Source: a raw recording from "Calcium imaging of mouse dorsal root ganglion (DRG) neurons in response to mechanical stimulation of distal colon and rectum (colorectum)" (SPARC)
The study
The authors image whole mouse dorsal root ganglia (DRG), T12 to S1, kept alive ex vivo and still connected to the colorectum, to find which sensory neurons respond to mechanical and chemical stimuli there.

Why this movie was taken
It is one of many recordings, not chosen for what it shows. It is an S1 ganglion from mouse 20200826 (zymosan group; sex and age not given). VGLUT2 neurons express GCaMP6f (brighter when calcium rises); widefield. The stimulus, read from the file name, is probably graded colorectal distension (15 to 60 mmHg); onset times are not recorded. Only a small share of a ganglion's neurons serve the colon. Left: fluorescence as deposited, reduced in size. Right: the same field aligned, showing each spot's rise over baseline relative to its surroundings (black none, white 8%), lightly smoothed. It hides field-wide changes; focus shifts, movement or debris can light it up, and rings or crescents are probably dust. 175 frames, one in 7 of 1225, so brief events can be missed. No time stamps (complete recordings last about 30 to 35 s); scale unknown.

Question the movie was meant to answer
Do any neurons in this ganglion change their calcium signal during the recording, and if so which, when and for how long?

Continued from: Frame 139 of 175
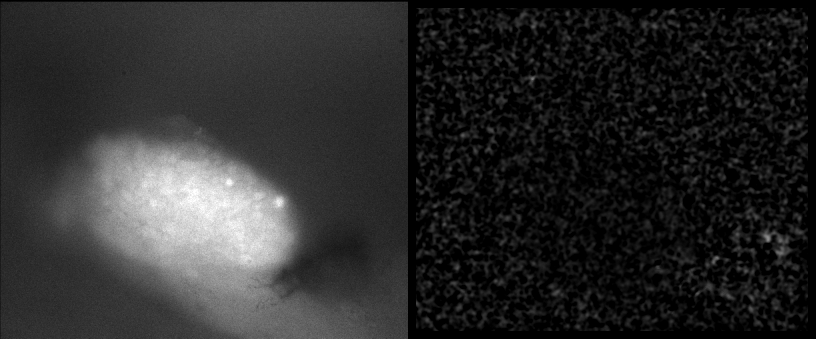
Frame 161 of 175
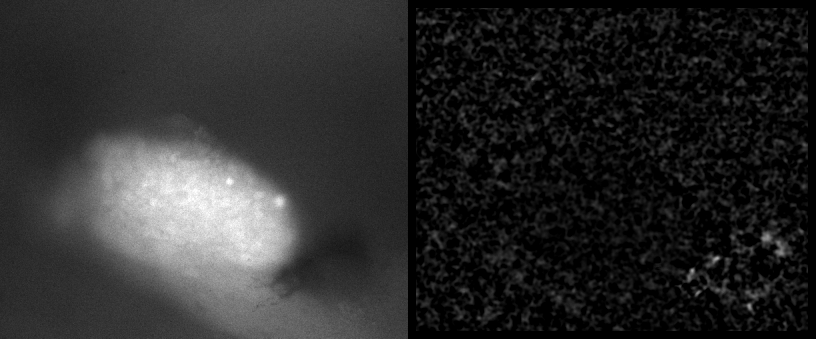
The ganglion's neurons stay quiet for these roughly 4 s (if the recording lasts 30 to 35 s), and so does the tissue around them. After the displacements that began near frames 7, 40, 73 and 105, another was due around frame 139 if the cycle were endless, but the ganglion stays at its starting position. The marginal soma's signal stays away too, so it remains tied to displacement. Four growing pulls and then none suit a four-step distension that has ended better than bath flow or rhythmic contractions, though no pressure record confirms it.

The cell stays bright in raw fluorescence, yet a small soma-sized dark gap persists there. Its image is broader and dimmer at the centre than in most earlier rest periods, so slow focus drift, with some bleaching, explains the gap. A discharge that has now stopped is still possible but not required.

Beyond the nerve end, patches and streaks beside the dark strands strengthen and keep changing shape, so tissue there is probably still drifting in focus. They lie outside the ganglion's soma-filled body. The central neuron remains silent and the smaller bright one shows only a slow gain of a percent or two, opposite to the marginal cell, with no visible recruitment by gut stretch.

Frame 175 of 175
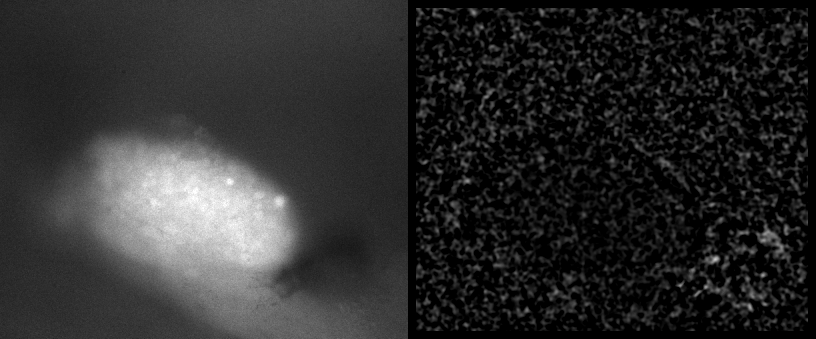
The ganglion's neurons end the recording at rest, with no soma producing a distinct calcium rise in these last 2.5 s or so (if the recording lasts 30 to 35 s). The marginal soma stays bright in raw fluorescence but at or below baseline, the central neuron is silent, and the ganglion stays at its starting position. The flicker strengthens at once inside and outside the ganglion in the final frame, as it did in the first, so it is noise at the ends of the smoothed record, and the faint line along the upper margin then is no evidence of movement. The patches beyond the nerve end remain moving or defocusing tissue.

Over the whole movie, only the central neuron probably fires: a rise lasting about a second from frame 2, before any displacement, and a smaller one near frames 22 to 24. It is silent through the three larger pulls, so it does not behave like a neuron encoding stretch intensity. The marginal soma's plateaus all followed displacement and sharpening. No group of neurons responded together or for long, as stretch of an inflamed colon might have produced. With deep cells blurred and no pressure record, this does not show that the ganglion lacks colonic afferents.

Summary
S1 DRG neurons carry signals from the periphery, including the colorectum, to the cord. Spikes invading a soma open calcium channels, brighten GCaMP6f and fade as calcium is cleared. Times assume 30 to 35 s in total. A central neuron rose about 4% by frame 2 (0.4 s), while the tissue was still, and faded within about a second, as a single spike can do here (PMC6513768). It rose again by about 2% near frames 22 to 24 (about 4 s).

The whole ganglion was displaced four times, near frames 7–31, 40–64, 73–97 and 105–130, by about half, three quarters, one and one and a half soma widths, and settled back each time. None followed. The 4.5 to 5 s holds fit a published protocol of 15, 30, 45 and 60 mmHg in 5 s steps (PMC6513768), and another recording of this ganglion shows displacements at the same times, so distension pulling on the nerve is the likeliest cause.

The marginal soma's signal followed those pulls, reaching about 4, 5, 7 and at least 8% (display limit) at its brightest point. Mostly this was refocusing: its centre brightened while its halo weakened, and the bright neuron beside it changed the opposite way. Most other neurons showed no distinct rise.

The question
Partly. The central neuron probably changes calcium twice: for about a second from frame 2, and more weakly for about 0.6 s near frames 22 to 24. The first event precedes all displacement; the second falls within the first, while the tissue is held still. It stays silent through the three larger pulls.

The marginal soma clearly changes signal in four spells of about 4 to 5 s, strongest at frames 108–129, and is at baseline by 139 and at 175. Most of this is focus: it starts and ends with displacement, its image sharpens, its total light rises by at most about 6%, and it shows only weak, ungraded signals of about 1 to 2% in the other recording, although the cell is partly clipped there. A small calcium contribution is not excluded. No group recruitment appears, though deep cells or very small events could be missed.

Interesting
1. The ganglion itself is displaced in four timed, growing steps, suggesting that colonic distension pulls on its nerve. Displacement is certain; distension as the cause is likely but unrecorded. The steps could serve as a stimulus clock, and traction might itself excite axons or somata. Test: align with the pressure record, then pin the nerve, or pull it without distending the colon.

2. The marginal soma mimics a slowly adapting, graded stretch afferent, yet its signal is mainly refocusing. Moderate to high confidence in focus; low confidence in any added calcium. Test: add a calcium-insensitive red marker and volumetric imaging, and block spikes with lidocaine at the colon.

3. The central neuron fires once before the first pull and perhaps once during it, then not during larger ones. Low-threshold muscular afferents respond at all four pressures (PMC6513768), so sparse spontaneous firing fits better than stretch coding. Moderate confidence in the first event, low to moderate in the second; sensitisation by zymosan is a guess. Test: long unstimulated recordings from zymosan and control mice, with every frame analysed and soma spikes recorded.

